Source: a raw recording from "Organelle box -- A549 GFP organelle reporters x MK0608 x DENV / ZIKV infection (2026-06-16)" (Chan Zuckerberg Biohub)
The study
Live human A549 lung adenocarcinoma cells carry one GFP organelle marker and one mCherry virus reporter. Wells combine no infection, dengue or Zika virus with MK-0608, an inhibitor of viral genome replication, or its solvent DMSO.

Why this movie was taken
It is one of 16 fields of the dengue plus DMSO condition with this marker; companion wells are uninfected or given MK-0608 (30 µM). Top left: GFP-G3BP1, a stress granule marker. Top right: label-free phase, one plane. Bottom left: mCherry pAL40, a dengue infection sensor; from general knowledge, not the record, such sensors are anchored in the endoplasmic reticulum and move into the nucleus once cut by the viral protease. Bottom right: merge, GFP green, mCherry magenta. Four frames, at 0, 6, 12 and 18 h after the first; filming began a few hours after virus was added, dose not given. 0.353 µm per pixel. Spinning-disk confocal; GFP is a maximum projection that may not span the cells' whole depth. Gamma is 0.7, bright parts can saturate, and bleaching, drift and focus are uncorrected. Cells can move, divide or detach unseen between frames; fields may overlap.

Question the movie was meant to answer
In dengue-exposed cells without the antiviral, what do G3BP1 and the sensor do over 18 h, and do cells differ?

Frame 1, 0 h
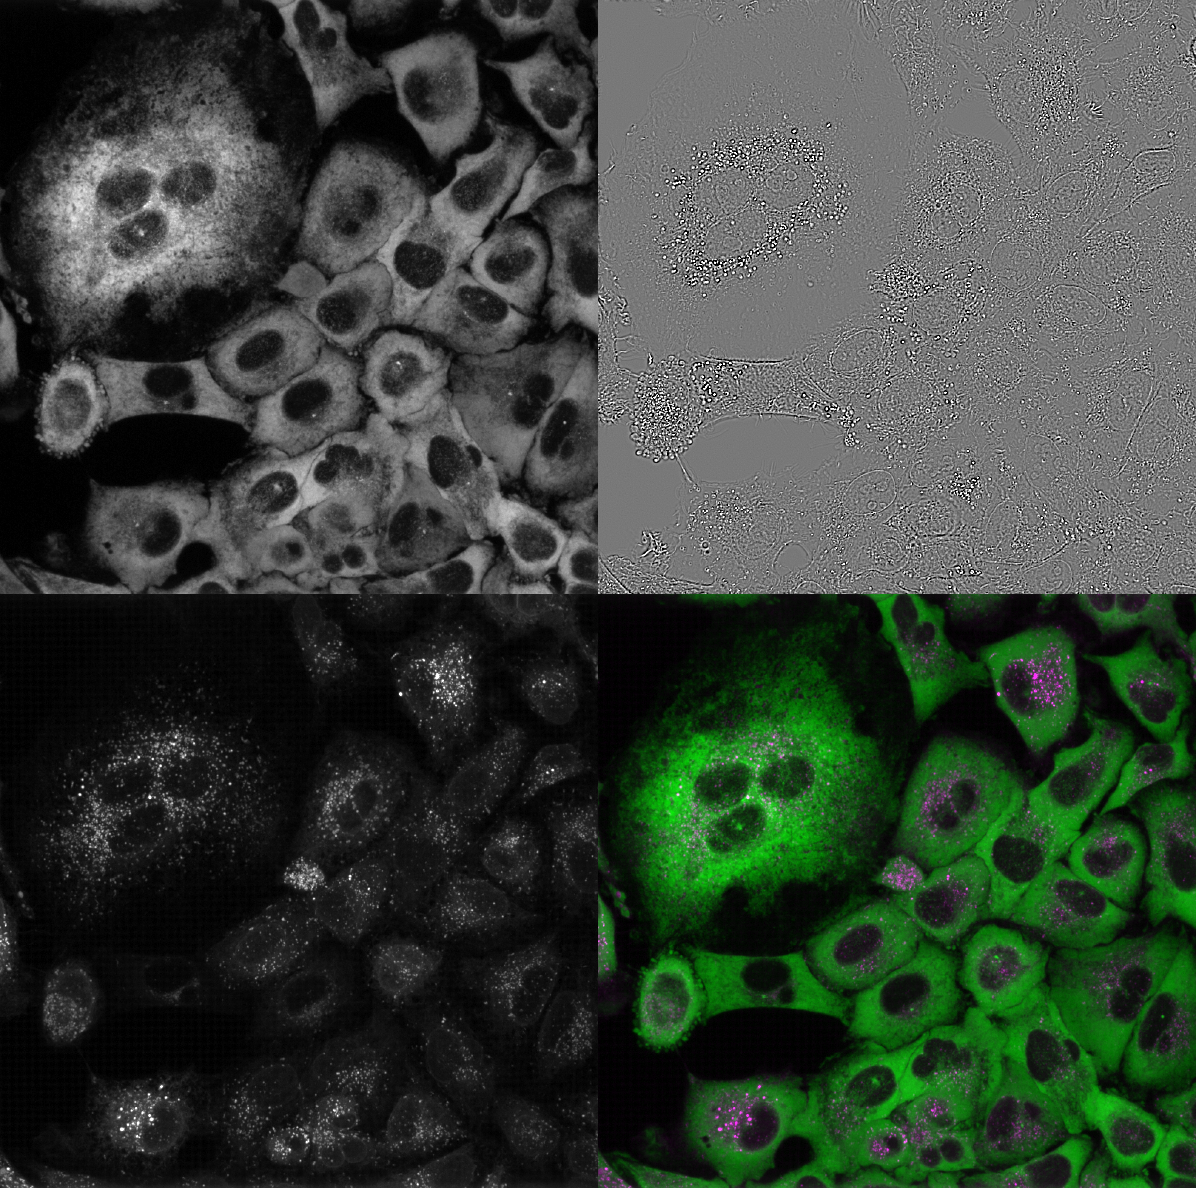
These A549 cells hold G3BP1 ready in the cytosol. G3BP1 is an RNA-binding protein that condenses with stalled mRNAs into stress granules when translation initiation fails, for example after PKR senses viral double-stranded RNA. Dengue translates its genome at the ER and replicates on remodelled ER membranes; in other studies, flaviviruses often suppress stress granules. The viral protease should free the sensor to enter the nucleus, so with replication uninhibited the two reporters ask which cells become infected and whether they mount this stress response.

At this first time point most cells look unstressed: G3BP1 is spread through the cytoplasm and largely excluded from nuclei. A few cells have one or a few small bright dots, too sparse to call a stress granule response. Sensor is mostly in perinuclear puncta, with no clear nuclear filling, so protease activity is not yet evident, though uninfected and early-infected cells cannot be told apart. The puncta differ from a simple ER network and may be sensor in lysosomes, where mCherry resists degradation; their abundance varies from cell to cell, probably through expression or turnover.

The population is already uneven. One huge, flat cell has three nuclei ringed by phase-dense granules, possibly from failed division or fusion, and a compact, blebbed cell at the edge of the cell-free gap may be dying or dividing.

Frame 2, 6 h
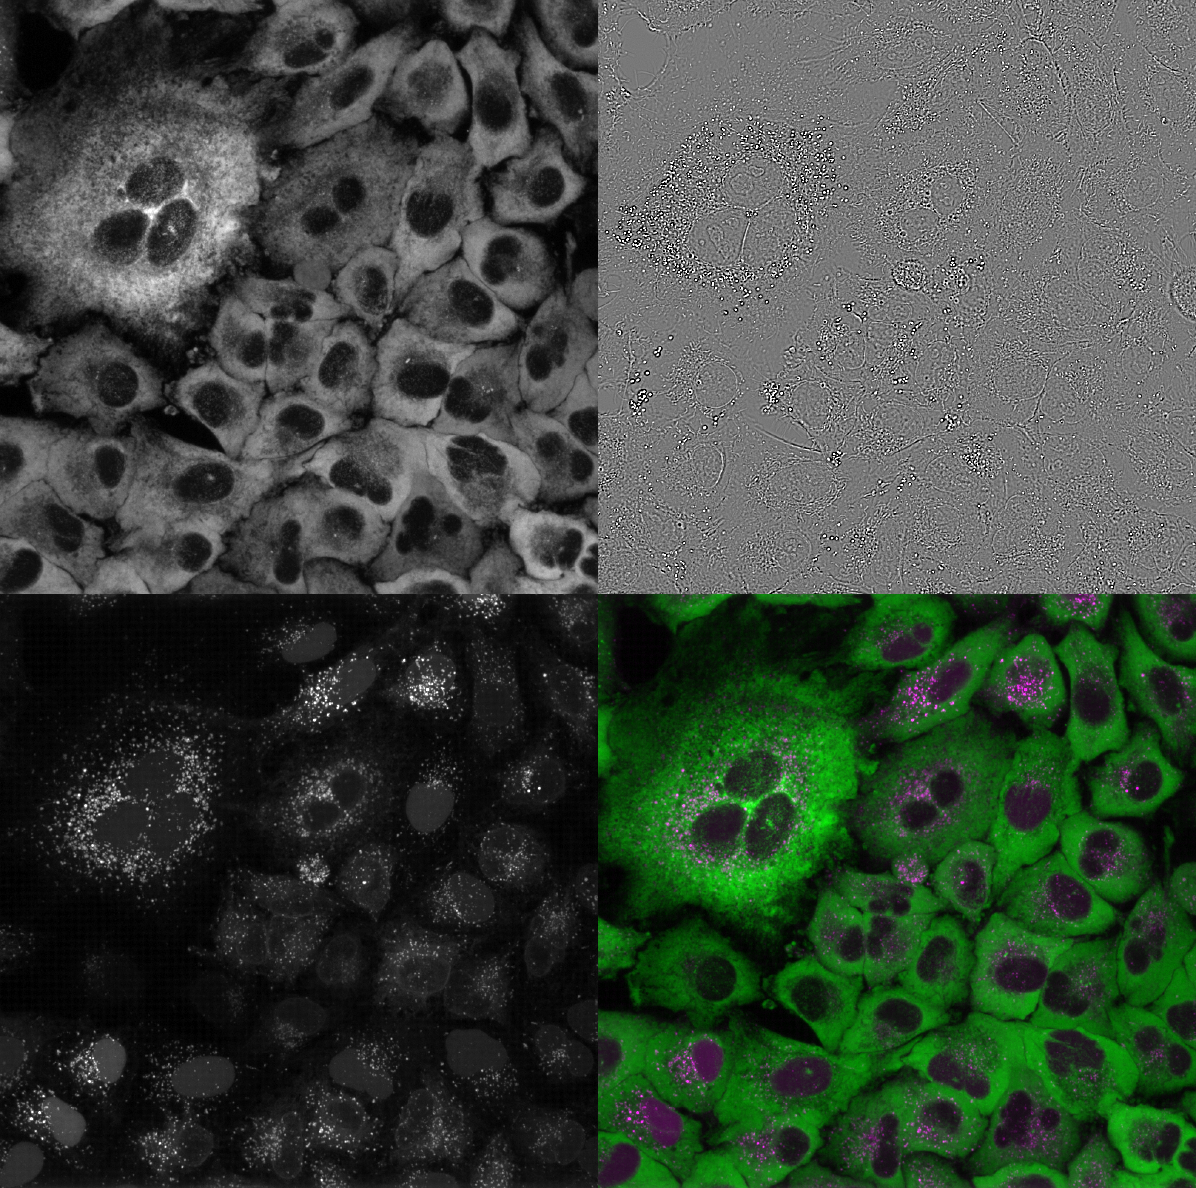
The dengue protease has probably become active in a subset of cells, since sensor now fills roughly a third of nuclei, where almost none were filled at 0 h. Two neighbouring cells near the former gap have the strongest nuclear sensor, about twice that of other filled nuclei; filling is weaker but real in the three nuclei of the giant cell, which have more than doubled since 0 h, while many neighbours remain unfilled. This unevenness could reflect when each cell was infected, how fast viral protein accumulates, or how much sensor it makes. Uninfected companion cells show no comparable filling at this time, so background cleavage is an unlikely cause. Cytoplasmic puncta persist beside filled nuclei and are just as common in uninfected cells, fitting a sensor pool, perhaps lysosomal, that the protease does not reach.

G3BP1 stays diffuse in the cytoplasm of cells with and without nuclear sensor, with only occasional dots. Protease activity therefore precedes any obvious stress granule response: dengue may suppress it, or translation may not yet be blocked, though brief granules could be missed between frames.

The monolayer has also nearly closed its gap, and the blebbed cell can no longer be identified, so its fate is unknown.

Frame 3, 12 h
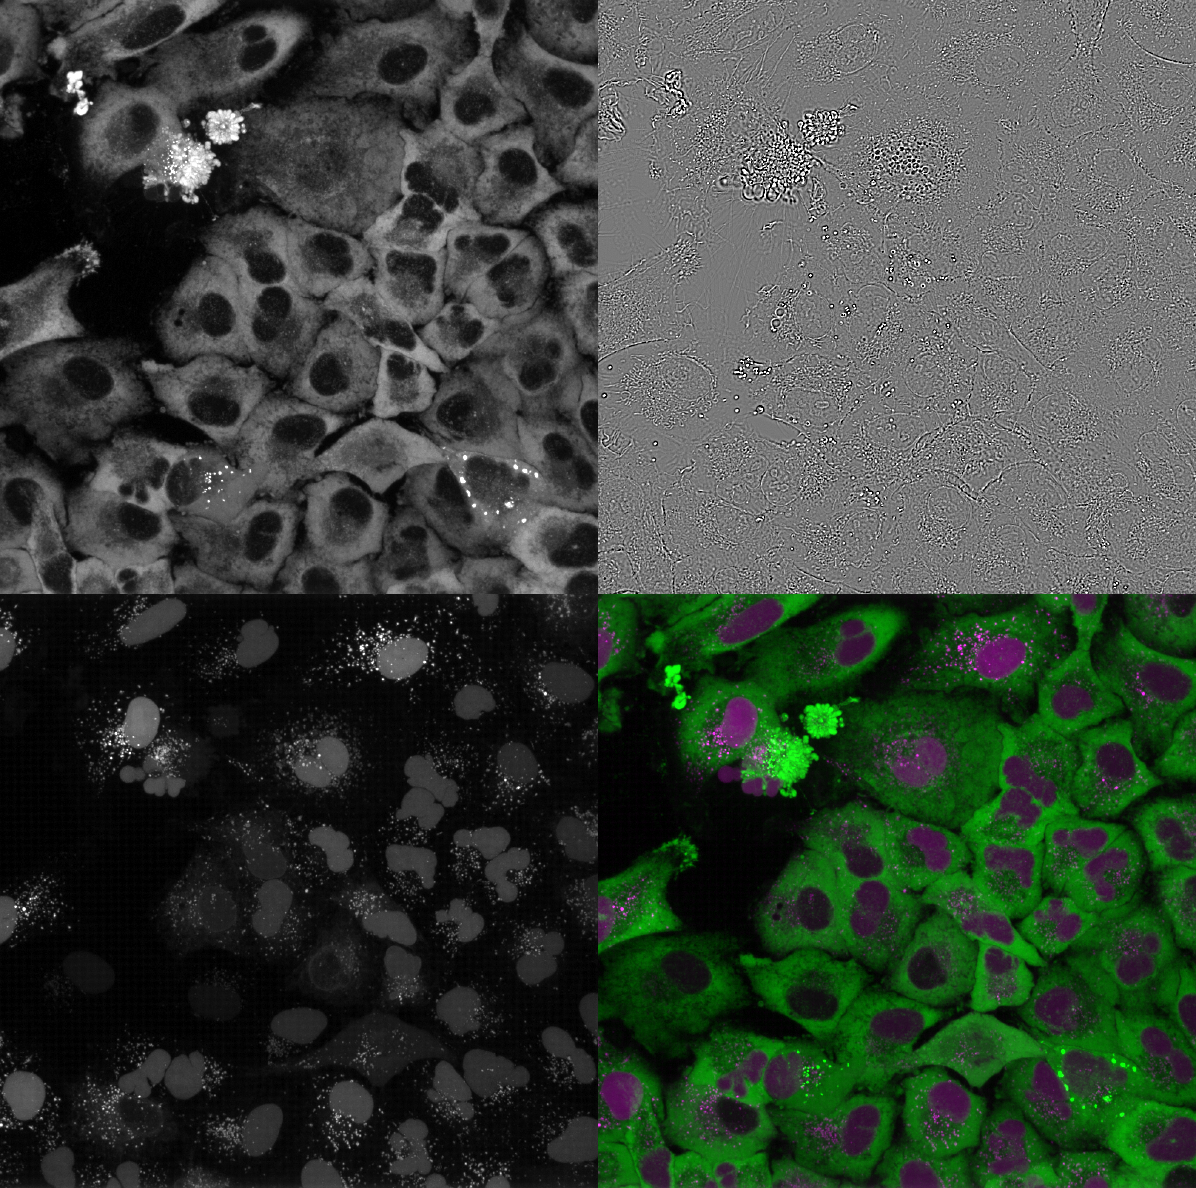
Dengue protease activity has probably spread through most of the layer: sensor now fills the majority of nuclei, and the faint reticular haze around filled nuclei has largely gone, as expected if cleavage empties the ER pool faster than synthesis refills it. At least two cells lag, keeping a reticular, ER-like sensor pattern around an unfilled nucleus. A spindle-shaped cell is different: G3BP1 and smooth, non-reticular sensor fill it throughout, apart from a thin G3BP1-poor bar, so it is probably in mitosis, with cleaved sensor released as the nuclear envelope opened. Many nuclei are indented or lobed, but uninfected A549 cells also have lobed nuclei, so this is not by itself a sign of infection.

Two sensor-positive cells in the lower part of the layer have condensed G3BP1 into many bright cytoplasmic foci, probably stress granules. PKR sensing of viral RNA could trigger this, but most sensor-positive neighbours keep G3BP1 diffuse. Infection alone therefore seems insufficient, consistent with viral suppression or with brief granules missed between frames.

The giant cell is no longer recognizable, and a gap has reopened where it lay. Bright, blebbed bodies at its edge suggest cell death, and sensor-filled nuclear lobes beside one suggest that the protease was active in it. Whether they derive from the giant cell, and whether virus killed it, is unknown.

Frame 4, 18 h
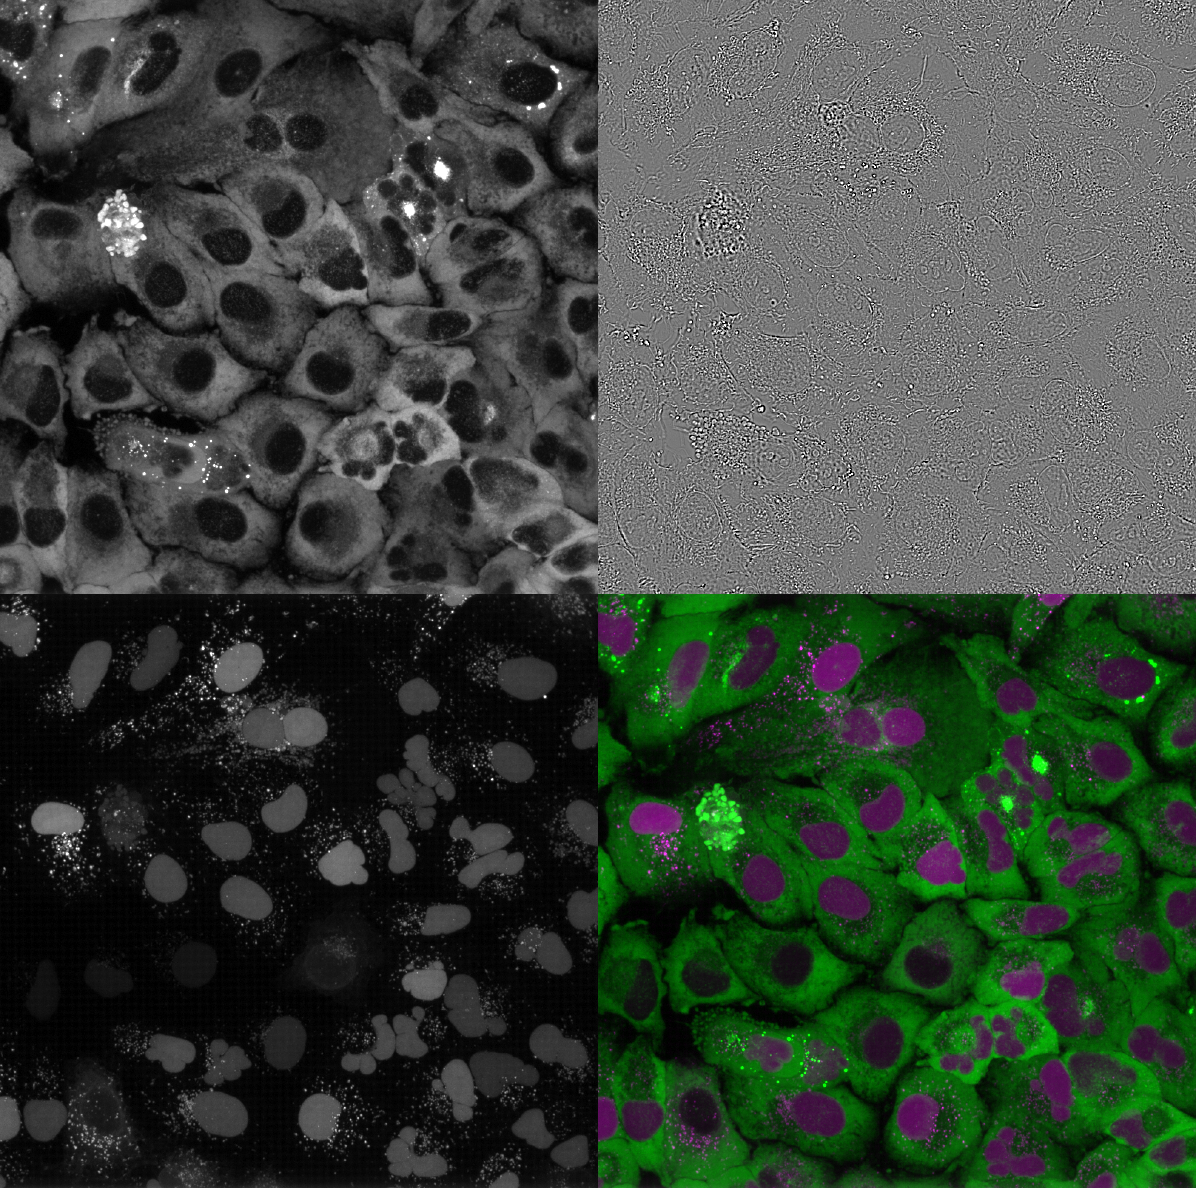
Late in infection, a growing minority of cells condense G3BP1, while most sensor-positive neighbours still keep it diffuse. Foci or clumps now appear in about half a dozen cells, all with sensor in their nuclei, against two at 12 h. At the lower left foci now surround two adjacent lobed nuclei, so the earlier cell probably retains them, but its boundary with its neighbour is unclear. The cell on the right, recognizable by its broad lobed nucleus, has lost its granules, so they can dissolve within hours. Late PKR activation fits: in dengue-4-infected A549 cells, PKR-dependent eIF2α phosphorylation rises after 12 h and peaks at 24 h (PMC10653888). Not every spot need be a stress granule: large clumps beside a lobed nucleus may be aggregates, and cells near the former gap may have taken up debris.

Several nuclei are strikingly multilobed, yet sensor fills every lobe. Two lie back to back, each curving around a rounded G3BP1-rich area, about where the probable mitotic cell was at 12 h; they could be daughters of a faulty division. Alternatively, ring-shaped replication compartments, seen with Zika and dengue, may press on them; Zika's make nuclei bean-shaped (PMC8699624).

At least two reticular cells still have unfilled nuclei. The few dim nuclei instead stand out from almost sensor-free cytoplasm, so those cells probably make little sensor rather than escaping infection. Spreading cells have largely closed the gap, and another blebbed, probably dying body lies among them.

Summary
Dengue translates its genome at the ER, where its protease should cut the membrane-anchored sensor and free mCherry to enter the nucleus. G3BP1 reports separately whether stalled mRNAs condense into stress granules. At 0 h, sensor lay mainly in perinuclear puncta, and G3BP1 was diffuse in the cytoplasm apart from a few dots. By 6 h, sensor filled roughly a third of nuclei without an obvious granule response. By 12 h, most nuclei contained sensor, the ER-like haze around them had faded, and two sensor-positive cells had many G3BP1 foci. By 18 h, about half a dozen sensor-positive cells had foci or clumps, one of the two earlier cells had lost its foci, and most infected-looking neighbours kept G3BP1 diffuse. Probably the virus suppresses granules in most cells, although brief ones could fall between frames. Many nuclei were lobed at 12–18 h, some strikingly, but lobed nuclei also occur without infection. Blebbed bodies suggest that some cells died, yet neighbours spread and largely closed the gap that had reopened by 12 h.

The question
The movie answers largely. Sensor moves into a subset of nuclei by 6 h and most by 12 h, remaining there at 18 h. G3BP1 condenses later and in a minority: two cells at 12 h, about six at 18 h. Cells clearly differ: at least two keep reticular sensor around an unfilled nucleus at 12 and 18 h, a few with dim nuclei probably make little sensor, and most sensor-positive cells lack foci. Sensor entry comes first in the population. Companion fields support a viral cause: two uninfected fields kept sensor out of nuclei and G3BP1 without many-focus cells for 18 h, while one MK-0608 field showed later filling, in about a tenth of nuclei at 6 h, a third at 12 h and just over half at 18 h, with foci in very few cells. The drug thus seems to delay rather than abolish protease activity, but few fields were compared and wells were not replicated. Six-hour gaps still prevent reliable tracking or detection of brief granules.

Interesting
First, some nuclei become strikingly multilobed, and at 18 h two back-to-back nuclei each curve around a rounded, G3BP1-rich area, about where a probable mitotic cell lay at 12 h. Faulty division could explain this pair; ring-shaped replication compartments, described for Zika and dengue (PMC8699624), are an alternative. The shapes are clear, but an infection-linked increase is not established, because uninfected nuclei are often lobed too. Stain dsRNA, NS4B, lamin and tubulin, film faster, and compare uninfected and MK-0608 wells.

Second, at least two cells keep ER-like sensor and an unfilled nucleus among filled neighbours at 12 and 18 h. They may have escaped infection, been infected late, responded to interferon or processed sensor poorly. The difference is clear, identity across frames probable, cause unknown. Stain NS3 and an interferon-induced protein such as IFIT1.

Third, G3BP1 forms scattered foci in some cells but large clumps beside a lobed nucleus in another at 18 h, and one cell lost its foci between 12 and 18 h. Reversible foci fit stress granules; the clumps may be aggregates or engulfed debris, with low confidence. Test with poly(A) RNA and eIF3 staining, cycloheximide and PKR knockout.

